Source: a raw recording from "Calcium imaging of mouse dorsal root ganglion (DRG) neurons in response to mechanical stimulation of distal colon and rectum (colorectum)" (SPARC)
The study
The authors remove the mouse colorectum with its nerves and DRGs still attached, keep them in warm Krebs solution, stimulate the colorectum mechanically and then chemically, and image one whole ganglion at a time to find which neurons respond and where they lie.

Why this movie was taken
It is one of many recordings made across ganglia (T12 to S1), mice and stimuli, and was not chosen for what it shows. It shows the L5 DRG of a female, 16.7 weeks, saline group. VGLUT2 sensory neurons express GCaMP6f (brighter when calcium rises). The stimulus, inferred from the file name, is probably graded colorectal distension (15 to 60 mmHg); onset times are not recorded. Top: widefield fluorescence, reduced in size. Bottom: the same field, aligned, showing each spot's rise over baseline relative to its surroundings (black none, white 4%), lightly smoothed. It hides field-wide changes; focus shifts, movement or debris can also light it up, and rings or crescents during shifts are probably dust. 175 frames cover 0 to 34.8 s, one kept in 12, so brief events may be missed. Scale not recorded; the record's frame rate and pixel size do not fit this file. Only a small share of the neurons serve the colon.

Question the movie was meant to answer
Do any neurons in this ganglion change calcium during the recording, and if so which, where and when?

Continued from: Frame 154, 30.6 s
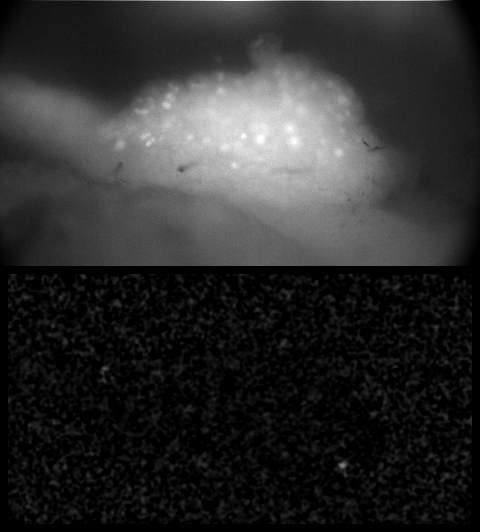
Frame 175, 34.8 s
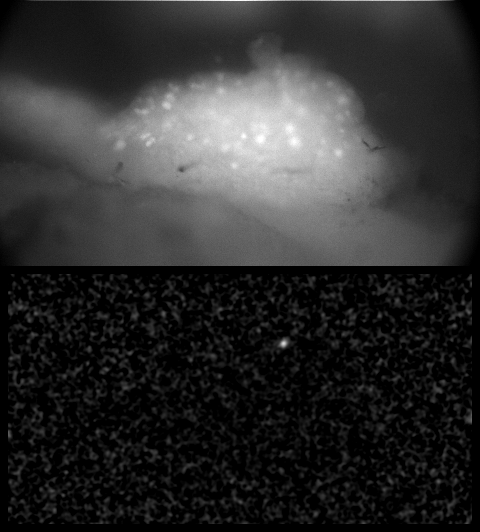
The neuron at the base of the protrusion has sped up its firing, and calcium is again entering its soma faster than pumps clear it. Its signal never quite disappears: it is faintest at 30.8 s, stronger by 31.2 to 32.0 s, clear by 32.8 s, and bright and compact from 33.2 s to the end. This climb takes 2 to 3 s, against about half a second in the two previous spells, which suggests that its spike rate rises gradually. The ganglion rests in place throughout, so no distension step drives it.

The lower-margin neuron clears the rest of its calcium, fading through 32.6 s to near background by about 33 s. A decline lasting nearly 4 s is slower than a lone GCaMP6f transient, so its firing probably tapered off.

No other neuron joins. The protrusion neuron is the most persistent responder, active repeatedly from about 3.7 s; the lower-margin neuron fired once, slowly and strongly, and the outer-margin and central neurons in briefer, repeated spells. If the four tissue shifts mark the distension steps, no cell's activity follows them consistently, so independent firing is likelier than distension drive.

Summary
In this L5 ganglion, spikes from a sensory neuron's peripheral axon can invade its soma, open voltage-gated calcium channels and brighten GCaMP6f. Pumps and buffers then clear the calcium. Most labelled neurons showed no clear local change, and activity was sparse and staggered.

A central soma was raised from 0 s, faded by about 8 s, and rose again more weakly at about 13.6–16, 18–20, 22–24.5 and 25.6–28 s. A neuron at the base of the protrusion was active from about 3.7 to 9 s, 16.5 to 20 s and 23 to 30 s, then climbed again from about 31 s and was still bright at 34.8 s. An outer-margin neuron rose at 5.4–7.0 s and in three transients near 9.0, 10.0 and 11.2 s. A lower-margin neuron rose slowly from 23.6 s, peaked near 27.3 s and faded by about 33 s. Briefer, weaker rises appeared at the lower edge toward the nerve (7.6–11 s) and at two sites around 15 s.

The ganglion was displaced four times, each for about 5 s and each time further: about 5.0–9.6, 11.2–16.0, 17.7–22.4 and 24.1–29.0 s. The same sequence occurs in another distension recording of this ganglion and not during shear, and it matches the published 5-s steps of 15 to 60 mmHg (PMC6513768). These shifts probably mark the distension steps. Spells outlasting GCaMP6f's usual decay suggest continued firing, although spikes were not recorded.

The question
Yes, a few neurons change calcium. Four are well supported: the protrusion neuron (bright at 17.2, 24.2 and 34.8 s), the central soma (0.0 s, again at 18.4 and 25.8 s), the outer-margin cell (6.0 and 11.0 s) and the lower-margin cell (24.6 to 29.2 s). Each kept its place and changed while the tissue was still; the central, outer-margin and lower-margin sites are also active in other recordings of this ganglion. The lower-edge cell near the nerve is probable and the brief sites near 15 s are only possible.

The movie shows no broad recruitment, and probably no clear distension response. The protrusion and lower-margin neurons began before the shifts, the outer-margin cell fired around the first step but not during the stronger third and fourth, and the central cell fired both within and between steps at variable delays. In published work L5 held only 0.9% of colorectal afferents recorded in L5–S1 (PMC6513768). Step times are inferred from tissue motion, and brief events, deep cells or field-wide changes could be missed.

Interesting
1. The protrusion neuron's spells begin at irregular intervals of about 13, 6 and 8 s. This could be intrinsic bursting or slow drive from the periphery. The recurrence is fairly certain, the cause unknown. Recording spikes before and after cutting or silencing the peripheral nerve would separate them.

2. The lower-margin neuron took nearly 4 s to peak and nearly 4 s to fade. It began about half a second before the strongest probable step and declined just after that step ended. It shows similar slow swells during shear, without steps, so spontaneous drive is likelier, but pressure could have prolonged this one. Confidence is low with one case. Log colorectal pressure with the images and repeat the 60 mmHg step at irregular times: a pressure effect should follow the step.

3. The clearest responders were not the brightest somata. Brightly labelled cells may hold more indicator or resting calcium, so small relative rises could be harder to detect in them. Confidence is low to moderate, since depth also matters. Evoke spikes in all cells by stimulating the nerve, and compare responses against a calcium-insensitive red label.

